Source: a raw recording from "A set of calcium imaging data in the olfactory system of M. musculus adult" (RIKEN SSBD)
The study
In vivo two-photon GCaMP imaging at several stages of the adult mouse olfactory system, comparing activity during nasal airflow (natural breathing, artificial sniffing or continuous flow) and during odors at several dilutions.

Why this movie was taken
It is one of many trials, in a series using guaiacol or acetophenone under periodic or continuous airflow. Here the labels indicate guaiacol 1:1000 with continuous airflow; the odor itself may be pulsed. The target is olfactory bulb mitral/tufted cells, inferred to be dendrites in glomeruli. GCaMP variant and genotype are not given. Both panels show the same 509 x 24 µm strip. Top, gray: fluorescence, lightly smoothed. Bottom: dF/F against the 47-52 s mean, 4 µm blur: black no change, red +30%, yellow +80%, white +150% or more, blue -25%, cyan -50%. There are 207 frames, 0.106 s apart, each the mean of 3 scans, covering 47.0-68.8 s of a 76 s recording. Odor onset was not recorded; about 54 s is inferred from other trials in the series. Motion and bleaching are uncorrected and detector offset is not subtracted.

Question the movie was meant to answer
Does mitral/tufted fluorescence change around odor delivery under continuous airflow, and if so where, when and in which direction?

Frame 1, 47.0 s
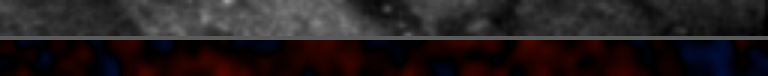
Mitral and tufted cells are the output neurons of the olfactory bulb. Each typically sends one apical dendrite into a single glomerulus, where it receives glutamate from the axons of sensory neurons that all express the same odorant receptor. Periglomerular and short-axon cells act on these apical dendrites, while granule cells contact the lateral dendrites of the same cells in a deeper layer (PMC2727791), so an odor can either raise or lower their firing. GCaMP reports the resulting calcium, which enters largely through voltage-gated channels during spiking and through synaptic receptors, so a fall can be seen only where there is resting activity to suppress.

This narrow strip probably crosses several glomeruli: broad, granular stretches of labelled neuropil are separated by darker gaps, which are likely periglomerular borders or vessels, with a few small bright spots that could be dendrites or somata cut in cross-section. Continuous airflow removes most of the sniff rhythm that normally drives sensory neurons through both odor and pressure, so the trial tests what guaiacol does without that rhythm.

The dendrites are now at rest, about 7 s before the inferred odor onset. Calcium deviates only weakly and patchily from the baseline mean, mostly slightly above it, with a small deficit near one end. Spontaneous firing, residual airflow drive, slight motion or photon noise could each explain this, and one frame cannot separate them.

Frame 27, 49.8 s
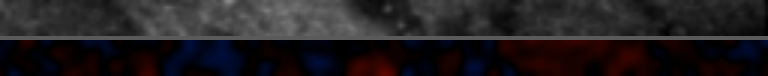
The mitral and tufted dendrites stay at rest, with no sustained rise or fall in calcium before the inferred odor onset. The brightest glomerular stretch starts slightly above its mean, dips by about 48 s, recovers by 49.3 s and is mixed again now. The dimmer neuropil beyond the dark gap does not follow it: it is mostly low at 49.3 s and slightly raised at 49.8 s.

Every deviation is well below 30% and reverses within about a second, so none counts as a response. Because these seconds belong to the baseline itself, small departures in both directions are expected. Some of the broader swings could be spontaneous activity shared by dendrites within one glomerulus, since sister cells receive common input and are electrically coupled. Photon noise or slight axial motion could produce the same pattern. The weak elevation at 47.0 s was therefore not a lasting state, and an odor effect would have to outlast or exceed this flicker.

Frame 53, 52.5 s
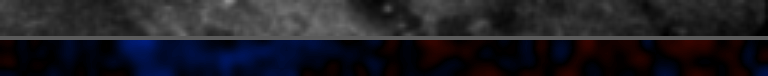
The mitral and tufted dendrites are still at rest about 1.5 s before the inferred odor onset, and their calcium wavers around baseline without settling higher or lower. The brightest glomerular stretch falls about 4% below its mean at 50.2 s, is a few percent above it at 51.6 s and is about 5% low again now. The dimmer neuropil beyond the dark gap is out of step, slightly raised at 50.2 s and slightly low at 51.2-51.6 s. The largest event is at the far end, where calcium rises almost 10% at 50.6 s and is back at baseline within about 0.3 s, perhaps a brief spontaneous burst. Such mismatches argue against one signal shared by the whole strip, such as a global brightness change.

The present dip covers the interior of the bright glomerulus as well as its border, and the tissue shows no measurable sideways shift, so it could be a lull in shared spontaneous firing or slight axial motion. Having just begun, it cannot yet be called suppression.

No 0.6 s rhythm exceeds about 1% in these dendrites, whereas in a periodic-airflow trial of the same strip resting calcium swings by about 21% on either side of its mean in step with the air. Airflow here therefore delivers almost no rhythmic drive at rest.

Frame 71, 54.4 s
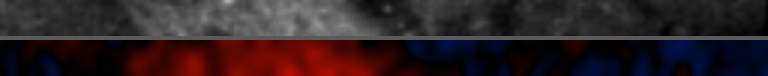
The mitral and tufted dendrites of the brightest glomerulus switch on together. Their calcium is mixed around baseline at 54.1-54.3 s, but by 54.4 s it is up by roughly 10-15% across the whole glomerular stretch. The rise comes just after the inferred odor onset, and a repeat trial of the same strip rises at almost the same time, so guaiacol is the likely trigger. Sensory neurons sharing one receptor probably release glutamate here, exciting sister dendrites directly and through external tufted cells, while electrical coupling helps recruit them together.

The increase exceeds the earlier flicker and fills the glomerulus's interior, which a sideways tissue shift at its border would not do. Axial motion is less likely because the neighboring neuropil does not brighten with it, but the rise still has to persist. Beyond the dark gap, calcium is patchily low but within resting fluctuations, so lateral inhibition cannot be claimed.

The dip at 52.5 s had largely faded by 52.8 s, so it was resting fluctuation, not suppression.

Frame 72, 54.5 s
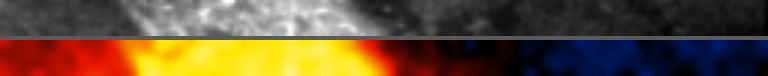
The dendrites of the bright glomerulus are now strongly and synchronously excited. In about 0.1 s their calcium climbs from 10-15% to roughly 80-100% above baseline, almost evenly across the interior, so the rise at 54.4 s was the foot of a real response. So steep a rise suggests a shared burst, with sensory glutamate probably amplified by external tufted cells and by coupling between sister dendrites. GCaMP lags calcium, so firing probably began earlier.

On the side away from the dark gap, the dimmer neighboring neuropil goes from near baseline to about 20-30%, strongest at the shared border. This could be a separate, weaker response, or light and labelled processes from the active glomerulus. Spillover alone fits less well, because the neuropil across the gap rises only faintly and near the border.

Farther off, calcium is about 5% low. It was only 2-3% low a moment ago, so lateral inhibition is still unproven.

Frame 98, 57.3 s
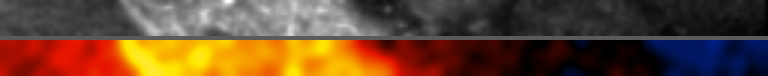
The mitral and tufted dendrites of the bright glomerulus fire in regular bursts, one every 0.6 s from the first. Calcium crests near 130% above baseline at 54.7, 55.3 and 55.9 s and near 120-125% at 56.5 and 57.1 s, falls to 25-40% between crests, and is passing through 66% now. Pulsed odor is the likeliest pacemaker. Resting calcium had no such rhythm, which argues against residual breathing, and trials of this strip with either odor show the same period, while intrinsic external tufted bursting should drift between trials. Elsewhere, mitral and tufted cells follow 2 Hz odor pulses (PMC9145232).

Beyond the dark gap, two more glomerular territories answer the first burst later. The nearer one starts by 54.6 s and crests at 54.8 s, the farther one at 54.9 s, both near 60%. They then adapt: the nearer settles to about 10%, while the farther gives ever smaller pulses between the bursts, 25% at 55.6 s and 13% at 56.8 s. These delays rule out a global brightness change and suggest different receptor inputs or inhibition.

The dim neuropil on the other side peaks near 50% at 54.7 s, then swings with each burst between about 10 and 35%. The far end has stayed 5-9% low since 54.5 s, as in the repeat trial, which favors weak suppression over drift.

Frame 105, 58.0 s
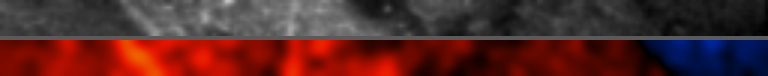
The mitral and tufted dendrites of the bright glomerulus go through another complete burst. Their calcium drops from about 66% above baseline to 29% at 57.4 s, climbs to roughly 95-120% at 57.6-57.7 s and sinks to about 22% by 58.0 s. The cycle keeps its 0.6 s period, as expected if each odor pulse delivers fresh sensory glutamate. The fall, with a time constant near 0.2 s, is within reach of common GCaMPs, whose signals decay at 1-5 per second at room temperature and faster when warm (PMC5138832), and no sideways shift accompanies it, so motion is not needed to explain it.

Beyond the dark gap, the farther neuropil swings weakly the other way, about 10% raised at 57.4 s and 58.0 s and 6% low at the peak. In a periodic-airflow trial, the same neuropil already lags the bright glomerulus by half a cycle at rest, before any odor. Its own timing of input, or a different mix of mitral and tufted dendrites, whose calcium peaks at different phases of the sniff (PMC7378796), therefore fits at least as well as inhibition triggered by the odor burst. The far end stays 7-10% low throughout.

The dim neuropil on the other side follows the burst weakly, from 13 to about 32%, on average some 0.04 s later. Scattered light would add no delay, so part of this signal is probably its own.

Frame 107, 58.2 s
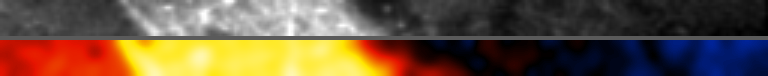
The mitral and tufted dendrites of the bright glomerulus fire another synchronized burst. Their calcium climbs from about 22% above baseline to 54% at 58.1 s and just over 100% now, almost evenly across the interior. This is the seventh burst since onset, and it starts on time for the 0.6 s cycle. The small spots in the dark gap barely move, arguing against a sideways shift. Shared glutamate input, probably amplified by external tufted cells, could recruit these dendrites together at each likely odor pulse.

Beyond the gap, calcium falls from about 10% above baseline to near or slightly below it as the burst builds, repeating the opposite phase seen in the previous cycle. Lateral inhibition could do this, but the neuropil's own later input, already fading when the next burst begins, would look the same. The far end stays about 10% low.

The dim neuropil on the other side rises from about 16-19% to 30% with the burst. Scattered light from the glomerulus may add to this, but could not by itself explain why its troughs and crests have both crept upward since 56 s while the bright glomerulus's crests have shrunk slightly.

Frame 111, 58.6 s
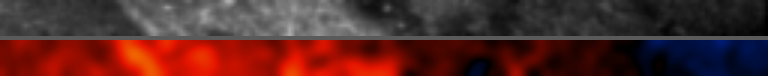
The mitral and tufted dendrites of the bright glomerulus finish this burst and relax together. Calcium crests near 115% above baseline at 58.3 s, is still about 80% at 58.4 s, then falls to 35-40% at 58.5 s and about 25% now. Troughs at 57.4, 58.0 and about 58.6 s keep the 0.6 s rhythm. Calcium clearance and GCaMP unbinding after firing stops, with a time constant near 0.2 s, could produce the whole fall. It would begin when sensory input pauses between likely odor pulses or when periglomerular cells feed back inhibition. A process along the outer border rises less at the crest and stays higher in the trough, perhaps through slower calcium clearance.

Beyond the dark gap, neuropil goes from slightly low at the crest to just under 10% above baseline, again in opposite phase, while the far end remains 5-9% low.

The dim neuropil on the other side crests with the burst at 58.3 s and falls only by about half, from 37 to 17%, suggesting a steadier component of its own beneath any scattered light.

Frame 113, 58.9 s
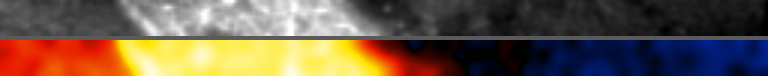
The mitral and tufted dendrites of the bright glomerulus fire the next synchronized burst, the eighth, keeping the 0.6 s rhythm. Their calcium climbs from about 25% above baseline to 74% at 58.7 s and roughly 112% now. This crest is a little lower than the 130-135% of the first bursts, so the response adapts slowly, perhaps as sensory release or receptor current declines. The whole interior is recruited together rather than by a spreading wave. Shared glutamate input, boosted by external tufted cells, probably drives this.

Beyond the dark gap, calcium falls in step, from about 7% above baseline to near it and then mostly 5-7% below. The low zone, previously confined to the far end, which is 9% low, now reaches much of the way toward the gap. Scattered light could not cause a decrease, and the repeated opposite phase could reflect lateral inhibition, although the same neuropil keeps this half-cycle lag in a periodic-airflow trial at rest, so later input of its own is at least as likely.

The dim neuropil on the other side rises with the burst to about 35-40%.

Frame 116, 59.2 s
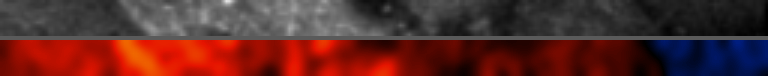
The mitral and tufted dendrites of the bright glomerulus end this burst together. Their calcium eases from about 112% above baseline to 105% at 59.0 s, then falls to about 60% at 59.1 s and 25% now. Another trough 0.6 s after the last keeps the rhythm. Calcium again stops short of baseline, probably because the next burst arrives before a decay lasting a few tenths of a second is complete. The outer-border process again stays highest.

Beyond the dark gap, the neuropil that was 5-7% low recovers to near baseline at 59.1 s and is now about 10% above it. Release from lateral inhibition would fit, but so would input of its own arriving half a cycle late. The far end does not join in: it stays about 7% low behind a sharp oblique border, which matches the edge of the brighter neuropil. It is therefore probably a separate territory, and the low zone's spread at 58.9 s was a passing phase of its neighbor.

The dim neuropil on the other side falls by about half, to 20-25%.

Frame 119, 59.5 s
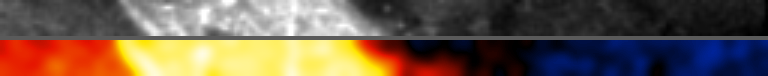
The mitral and tufted dendrites of the bright glomerulus fire another burst, on time for the 0.6 s rhythm. Their calcium goes from about 25% above baseline to 37% at 59.3 s, 87% at 59.4 s and roughly 116% now, nearly evenly across the interior. The small first step probably means only that this frame caught the very start of the burst, since the sampling drifts relative to the cycle. Each odor pulse probably renews the sensory glutamate, and external tufted cells may help recruit the sister dendrites.

Beyond the dark gap, calcium is already more than halved at 59.3 s, before the steep rise, and most of the neuropil is now 5-7% low, merging again with the far end. So early a fall weakens inhibition triggered by this burst as the sole cause. Decay of the neighbor's own half-cycle-late activity would start at just this time, though GCaMP's lag blurs the order.

The dim neuropil on the other side barely changes at 59.3 s, then rises with the burst to 30-40%.

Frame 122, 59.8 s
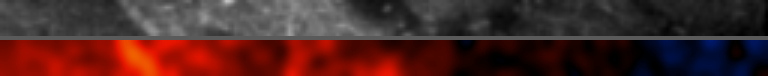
The mitral and tufted dendrites of the bright glomerulus relax together, ending another 0.6 s cycle. Their calcium falls from about 116% above baseline to 90% at 59.6 s, 46% at 59.7 s and about 18% now, slightly deeper than the previous trough. The proportional loss measured against rest grows at each step, but resting fluorescence already includes spontaneous activity. If firing stops, calcium should relax toward a lower floor, and a simple decay over about 0.2 s would then give this course without any motion. Periglomerular inhibition or a pause in sensory input between likely odor pulses could end the firing. The outer-border process again stays highest, near 45%.

Beyond the dark gap, calcium recovers to about baseline at 59.6 s, while the bright glomerulus is still strongly active, but reaches only 2-3% above it by 59.8 s, the weakest of its out-of-phase pulses so far. Release from inhibition after the burst cannot easily explain so early a start; later input of its own fits better. The far end stays about 5% low.

The dim neuropil on the other side holds near 35% at 59.6 s, then falls to about 20%.

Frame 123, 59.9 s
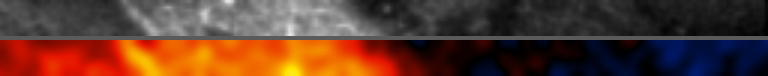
The mitral and tufted dendrites of the bright glomerulus begin another synchronized burst as soon as the trough ends, keeping the 0.6 s rhythm. In about 0.1 s their calcium climbs from 15-25% above baseline to roughly 50-55% across the interior. The outer-border process leads, near 70%, as it also did in the trough, and one small patch approaches 80-90%. The sister dendrites rise together, probably through shared glutamate input and coupling. This is the tenth burst since onset, and its regular timing continues to suit pulsed sensory drive.

Beyond the dark gap, the neuropil slips from slightly raised to mixed around baseline, and the low zone extends a little from the far end. The opposite phase therefore recurs, but inhibition and input at a later phase cannot be separated here.

The dim neuropil on the other side rises with the burst, from about 20% to 25%.

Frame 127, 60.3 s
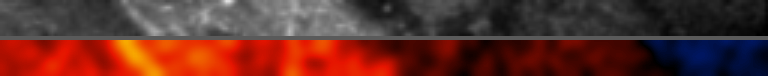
The mitral and tufted dendrites of the bright glomerulus complete another burst within the 0.6 s rhythm. Calcium surges from 50-55% above baseline to 100% at 60.0 s, crests near 112% at 60.1 s, then falls to about 73% and finally 33% now. The outer-border process again stays highest. Crests have declined only from about 134% at the first burst to 112% at this tenth one, and a repeat trial declines equally, so shared input and local recruitment adapt slowly but almost reset each cycle.

Beyond the dark gap, calcium dips 6-7% below baseline at the crest, then recovers, first in the neuropil nearer the gap at 60.2 s and now to about 10% above baseline up to the far territory's oblique border. Recovery again starts while the bright glomerulus is strongly active, so later input of its own remains at least as plausible as release from inhibition. The far end stays 6-7% low.

In the dim neuropil on the other side, one small spot reaches about 65% at 60.1 s against 40-45% around it. Scattered light should be smoother, so some labelled processes there are probably active themselves.

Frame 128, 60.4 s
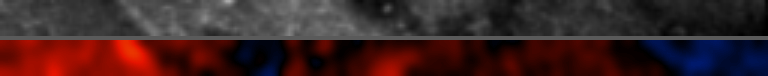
The mitral and tufted dendrites of the bright glomerulus fall silent or nearly so, in the deepest trough of the rhythm so far. Their calcium drops from about 33% above baseline to within about 10% of it across the interior, with small patches slightly below. Earlier troughs turned upward near 20-30%, so this one goes deeper because the next burst has not begun to lift it. Losing most of the remaining signal in 0.1 s does not require motion: if the cells have stopped firing altogether, calcium should decay toward a level below rest. Inhibition or an input pause could stop the firing. The outer-border process still holds about 30%, and a patch near the gap about 25%.

The dim neuropil on the other side stays near 20%, now above the bright interior. Scattered light from that glomerulus cannot sustain this, so the neuropil probably has its own steadier excitation.

Beyond the gap, calcium is still raised by 5-7%, and the far end stays low.

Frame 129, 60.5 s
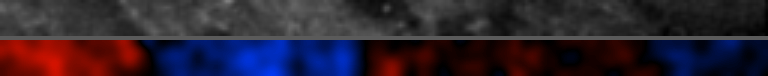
The mitral and tufted dendrites of the bright glomerulus fall below their resting calcium level instead of starting the burst due about now. Across the interior, calcium goes from within about 10% of baseline to roughly 10-20% below it, so the trough at 60.4 s was not the floor. Resting activity is therefore being suppressed, probably by periglomerular inhibition after strong firing or by loss of sensory drive. Ten bursts have passed, and other trials of this strip, with this odor or acetophenone, also stop after ten, so the train of odor pulses has probably ended. Calcium continues the same smooth decay, without a step that would suggest motion.

The dim neuropil on the other side stays near 15-20% up to a sharp border, confirming excitation that does not depend on light from the bright glomerulus and ruling out a global dimming.

Beyond the gap, calcium eases slightly, to about 3% above baseline, rather than rising further. Simple release from inhibition by the bright glomerulus therefore fits less well. The far end stays about 5% low.

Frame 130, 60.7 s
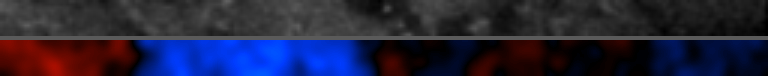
The mitral and tufted dendrites of the bright glomerulus sink further below rest just when the 0.6 s rhythm predicts a crest, so one burst has clearly been missed. Calcium goes from roughly 10-20% to 20-25% below baseline, and the outer margin, only slightly low before, now joins the rest. The drop is slowing, as expected if firing has largely stopped and GCaMP is settling toward a floor below that set by spontaneous activity. Periglomerular inhibition, loss of sensory drive or both could cause this.

Beyond the dark gap, calcium slips from slightly raised to mixed around baseline. This neuropil used to dip as the bright glomerulus burst, but now declines without one, so lateral inhibition from that burst is not needed for the fall.

The dim neuropil on the other side eases slightly, to about 15%, keeping its own excitation. The far end stays about 5% low.

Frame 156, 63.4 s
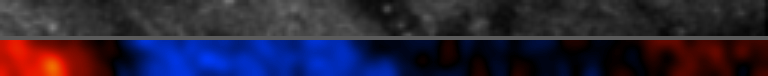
The mitral and tufted dendrites of the bright glomerulus have switched from bursting to lasting suppression. Their calcium bottoms out near 33% below baseline at 61.0-61.2 s, then creeps back to about 17% below by 63.4 s, with no burst seen. Loss of resting activity for over two seconds outlasts a missed cycle. Probable causes are periglomerular inhibition, weakened glutamate release from sensory axons, or afterhyperpolarization, perhaps after odor offset. A repeat trial sinks to the same depth at the same stage and recovers similarly, so slow axial drift or bleaching is an unlikely cause.

The dim neuropil on the other side does the opposite. Its outer part climbs from about 14% to 25-30% by 61.6 s and stays there, led by small processes near 40-45%, while the part bordering the suppressed glomerulus fades to about 10%. Sustained excitation is therefore local, possibly another glomerulus with persistent input.

Beyond the gap, most neuropil stays near or slightly below baseline. The far end recovers by about 61.5 s and flickers up to 5-10% above baseline at 62.8-63.4 s, so its earlier decrease was reversible. Because it began with the odor and also appears in the repeat trial, weak suppression is likelier than one-way drift.

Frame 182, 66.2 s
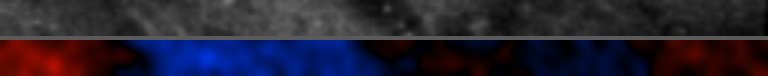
The mitral and tufted dendrites of the bright glomerulus remain suppressed and quiet, nearly six seconds after calcium first fell below rest. Their calcium eases only from about 17% to 12% below baseline, with no burst seen. Recovery this slow outlasts ordinary GCaMP decay and fast synaptic inhibition. It would suit prolonged GABA-B-type inhibition, reduced release from sensory axons or a slow afterhyperpolarization. A repeat trial shows a similar deficit at this time, so chance drift is unlikely to account for it.

The dim neuropil on the other side loses its sustained excitation. It falls from about 28% to 20% by 64.5 s, revives near 27% at 64.8 s with its small process again near 45%, then settles around 15%. The two territories thus both drift toward rest from opposite sides, as expected if odor drive has ended and its aftereffects are fading.

The far end flickers around and slightly above baseline, with one clear rise to 11-12% lasting about half a second near 65 s. It resembles the brief far-end event seen at rest and could be spontaneous, so a sustained rebound is not established. Nearer the gap, calcium stays around baseline.

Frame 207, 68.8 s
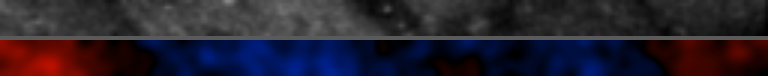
The mitral and tufted dendrites of the bright glomerulus recover most of the way from suppression but do not resume bursting. Their calcium rises from about 12% below baseline to roughly 8-9% below by 67.0 s, then hovers at 5-10% below. More than eight seconds after the drop began, the odor's aftereffect has nearly faded, probably as slow inhibition or afterhyperpolarization wears off and sensory release recovers. The small remaining deficit could include bleaching or axial drift, although a repeat trial ends at the same level.

The dim neuropil on the other side sinks to about 6-10% by 67.0-68.0 s, then edges up to 12-17% by 68.3-68.8 s. It remains above rest, so residual input or spontaneous activity may persist. The far end stays mostly 3-8% raised with a brief peak of 14% at 68.2 s. The repeat trial ends near baseline there, so a rebound after suppression is doubtful and spontaneous activity or drift may explain it. Nearer the gap, calcium only flickers.

Overall, calcium changes around the inferred odor onset in different directions in different territories: ten rhythmic bursts then suppression in one, sustained excitation in another, a strong first response followed by small half-cycle-late pulses beyond the gap, and a weak decrease at the far end.

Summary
Mitral and tufted cells carry the olfactory bulb's output. Sister cells share glutamate from sensory axons expressing one receptor, and local interneurons inhibit them, so each glomerulus can be driven up or down.

From 47.0 to 54.3 s calcium only flickers around rest. At 54.4-54.7 s the dendrites of the brightest glomerulus switch on together, from near baseline to about 130% above it. They fire ten bursts, one every 0.6 s, until 60.1 s, with crests declining slowly from 134 to 112%. The next burst fails, calcium sinks to about 33% below rest by 61.1 s, and it recovers to about 8% below by 68.8 s.

The dimmer neuropil beside it peaks near 50% in the first burst, follows the later ones weakly and stays 20-30% raised for several seconds after they stop. Beyond the dark gap, two territories crest near 60% at 54.8-54.9 s and then adapt; the farther one keeps giving small pulses half a cycle after the bursts. The far end is 5-9% low during the bursting. Shared input, external tufted amplification and periglomerular inhibition probably shape these patterns, but none was observed directly.

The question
Yes, fluorescence changes, and the direction depends on territory. The bright glomerulus rises from 54.4 s, is still well raised at 57.3 and 59.2 s, is near rest at 60.4 s, then stays below baseline to 68.8 s. The neighboring neuropil is raised throughout that period, while the far end is slightly low at 57.3-60.4 s. The rest frame at 47.0 s shows none of this.

The excitation is convincing because it is large, local and synchronous. A repeat guaiacol trial of the same strip reproduces the ten bursts, the suppression that follows and the weak far-end decrease, with no sideways tissue shift here, so drift is an unlikely cause. The far end's mild late rise is not reproduced. Odor onset and end are inferred, and no airflow-only trial was available, so guaiacol as the trigger remains an inference. Without detector-offset subtraction, percentages are probably underestimates.

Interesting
1. The bright glomerulus bursts every 0.6 s despite continuous airflow. The rhythm is absent at rest, and every compared trial gives ten bursts at this period, with either odor, so pulsed odor is much likelier than residual breathing or intrinsic external tufted bursting. The fall of each burst, with a time constant near 0.2 s, fits GCaMP decay without motion. Recording odor concentration and respiration, and delivering the odor without pulses, would settle it.

2. This glomerulus then stays suppressed for about eight seconds while its neighbor remains excited. Prolonged GABA-B inhibition, reduced sensory release or afterhyperpolarization could cause this. I am confident of the suppression, which recurs in the repeat trial, but not of its cause. Vary odor duration, block GABA-B receptors, and image sensory release with a glutamate sensor.

3. Neuropil beyond the gap swings opposite to the bursts. It lags by the same 0.3 s at rest in a periodic-airflow trial, its recovery can begin before a burst ends, and at 60.7 s it declines without one. Its own later input, or a different mix of mitral and tufted dendrites, is therefore at least as likely as lateral inhibition. Optogenetic drive of only the bright glomerulus could test this.

